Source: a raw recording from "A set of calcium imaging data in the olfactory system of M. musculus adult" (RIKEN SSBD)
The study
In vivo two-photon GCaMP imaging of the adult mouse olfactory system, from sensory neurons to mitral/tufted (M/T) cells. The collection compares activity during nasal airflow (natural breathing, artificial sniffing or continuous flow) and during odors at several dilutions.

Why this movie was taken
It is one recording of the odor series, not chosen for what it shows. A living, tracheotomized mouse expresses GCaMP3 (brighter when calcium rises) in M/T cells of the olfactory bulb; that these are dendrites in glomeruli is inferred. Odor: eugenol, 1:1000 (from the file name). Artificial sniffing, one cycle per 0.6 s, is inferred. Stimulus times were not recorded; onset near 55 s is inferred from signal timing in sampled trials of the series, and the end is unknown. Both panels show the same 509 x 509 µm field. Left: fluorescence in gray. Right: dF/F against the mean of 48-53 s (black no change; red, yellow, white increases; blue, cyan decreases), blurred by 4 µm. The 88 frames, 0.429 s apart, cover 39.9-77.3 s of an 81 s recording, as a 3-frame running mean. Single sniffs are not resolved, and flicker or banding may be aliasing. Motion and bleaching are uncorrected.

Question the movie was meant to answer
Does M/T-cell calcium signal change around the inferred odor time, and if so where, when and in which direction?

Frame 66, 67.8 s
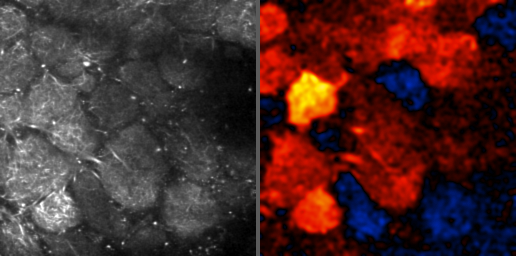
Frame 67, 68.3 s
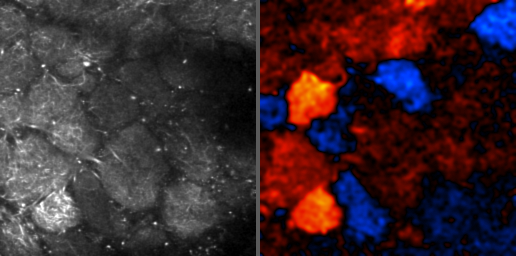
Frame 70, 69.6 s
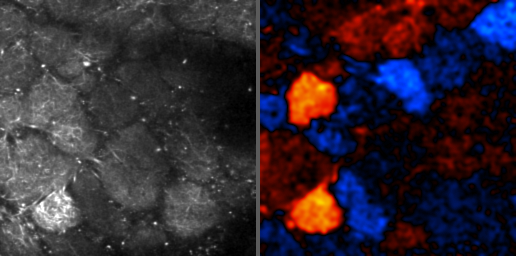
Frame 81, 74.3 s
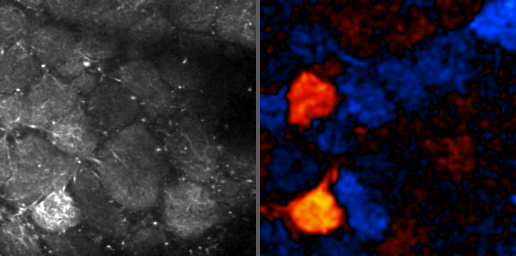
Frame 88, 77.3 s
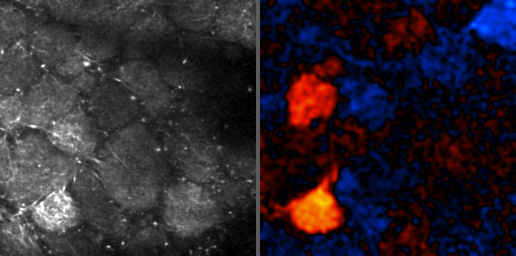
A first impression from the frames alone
Glomeruli excited by the odor undershoot their pre-odor level and recover at different speeds. In the frames, these tufts pass from raised to below reference within about a second around 67.4-68.3 s, with sharp glomerular limits. The elongated one recovers from about -26% to about -3%, the bright one returns to reference, the wedged one recovers late, and the corner one stays about 20% low. The notes give a rank correlation of about -0.6 between pre-odor sniff-rate fluctuation and depth of the fall. This suggests that the undershoot is a loss of ongoing airflow-driven input, probably because sensory neurons are adapted, so an odor would leave a glomerulus-specific 'blind' period to airflow. The wedged glomerulus fits poorly.

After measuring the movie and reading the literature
After an odor, some glomeruli dip and ripple less
When the odor signal ends, 9 of 17 measured regions of one mouse's olfactory bulb drop below their starting calcium level in both trials, and 5 of those 9 also show a smaller ripple at the sniffing rate (about half or less in 3), while the ripple continues elsewhere; the cause was not tested.

First, what is missing: no sensory-terminal, airflow-stop, pharmacology or air-only movie could be examined, so the proposed cause, adapted sensory neurons, is untested.

The tufts rise together near 55 s and fall together at 67.4-68.7 s, the inferred end of odor. In both trials 9 of 17 measured regions pass below every pre-odor window. Elongated reaches about -31%, corner -32%, wedged -20%, bright -12%. Elongated and bright are nearly back at the end; wedged bottoms late and is at -11%; corner is still at -20%. The field does not move, a different reference gives the same values, and neighbours are above reference at the same moment. The second trial repeats the ranking at rho 0.99. The observation is confirmed, in one field and one odor.

Is airflow-driven input lost? Frames at 2.33 Hz fold a 0.6 s sniff to 0.66 Hz, and a ripple is there before odor. During the undershoot it falls below every pre-odor window in both trials in 5 of 9 undershooting regions and in 0 of the other 8; it is about half or less in 3 of 9. It stays in right-lower and grows in late-lit and dominant, so sniffing continued. Injected ripples are recovered. In elongated and corner it partly returns.

Against this: relative to current fluorescence the loss is only 0.69/0.59 in elongated (0.52/0.33 in corner), so lower calcium and GCaMP3 nonlinearity may explain part. Four of 9 undershoot without repeatable ripple loss. The link across regions is modest (-0.47, -0.57). The wedge falls 20% with hardly any ripple to lose, so tonic activity is lost there. Postsynaptic or presynaptic inhibition would give the same picture in M/T dendrites.

Processing: the 3-frame mean passes about 19% of the ripple, equally before and after, so it shrinks amplitudes but should not create a selective loss. Aliasing hides waveform, and a changed waveform could mimic part of a loss. Averaging blurs the fall by about a second; the excerpt stops before corner and wedge recover. None creates opposite signs in adjacent glomeruli.

Nearest opened paper: prolonged odor lowers later M/T glomerular responses through peripheral adaptation (PMC4585128). M/T suppression usually accompanies reduced glutamate (PMC8059884) and basal activity depends partly on airflow (PMC13116878). Left as new is the selective undershoot with a reduced, partly recovering sniff ripple. The probable source, Iwata 2017, could not be read and may plot these trials. I call it a new case of a known kind.

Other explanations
1. Postsynaptic hyperpolarisation or bulbar inhibition (periglomerular, GABA-B on terminals): about 35%. For: lowers mean and ripple alike; M/T dendrites cannot separate it. Against, weakly: dominant and late-lit, among the most strongly or lastingly excited, do not undershoot, and undershoot is unrelated to odor peak (rho +0.24/+0.18).
2. Lateral inhibition from still-active glomeruli: about 10% as main cause, higher for wedge. For: wedge touches late-lit, bright touches dominant. Against: corner is far from both; wedge recovers from -20% to -11% while late-lit stays near +56%.
3. Changed airflow or removed background odor at valve closure: about 10%. A stop is excluded by persisting ripple; a modest flow change or odor-specific background is not. The ripple peak is slightly lower afterwards (0.64-0.66 against 0.66-0.67 Hz in most of six ROIs), within the poor resolution of an 8.7 s window.
4. Indicator nonlinearity at low calcium: cannot make the undershoot, but may explain part of the ripple loss (about 25% as its main reason).
5. Bleaching, focus or motion: under 3%, given recovery, registration, glomerular borders and opposite signs at the same time.

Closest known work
Nearest opened: PMC4585128 (passages): GCaMP2 M/T glomeruli, anaesthetised mice; 30 s of odor reduces later odor responses for minutes, attributed to peripheral adaptation. Same: glomerular after-effect of odor. Differs: tests later odor pulses; passages read do not report a baseline undershoot or a change in sniff-locked signal. What is left as new: the selective undershoot with reduced sniff-rate ripple.
PMC8059884 (passages): M/T calcium suppression nearly always accompanies reduced glutamate input; OSN adaptation is one cause offered. Its suppression window ends 0.5 s after odor.
PMC13116878 (passages): basal glomerular activity depends partly on OSN spiking and airflow; summarises Iwata 2017.
PMC3610170 (passages): sniff-locked M/T signals in clean air, and habituation; no post-odor loss seen.
PMC3027679 (passages): airflow drives M/T respiration-locked firing in rat.
PMC4219419 (passages): occasional mitral off-responses.
PMC8369031 (review passages): OSN and bulb adaptation.
PMC3578271 (passages): juxtaglomerular OFF and inhibited cells.
PMC11908152, PMC8127944, PMC8275716 (passages): suppression or inhibition, not this.
PMC10904487: no match for airflow terms.
Lecoq 2009 (PMC6666444): not in the open collection.

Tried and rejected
Motion, saturation, field-wide dimming: rejected.
Choice of reference window: rejected.
Stopped sniffing: rejected by persisting ripple.
Undershoot set by odor peak, late-odor level or adaptation drop: no relation, |rho| 0.34 or less.
Ripple loss as fitting artefact: rejected for elongated and corner by changing polynomial degree, start and length and by injection; wedge (0.03-0.66; injection 0.66-1.34) and top-right-2 (0.15-1.33) are less secure.
Subset of 10 ROIs chosen by outcome (rho -0.73/-0.72): biased, not relied on.
Pixel-grid correlation -0.28/-0.37 overall, -0.18/-0.24 in absolute units: weak and not independent.
Second harmonic (aliased to about 1.0 Hz): smaller in corner and wedge in both movies, but in elongated only in Eugenol_1 (0.65 to 0.56; 0.73 to 0.12), near noise.
Phase shift: unreliable, not claimed.

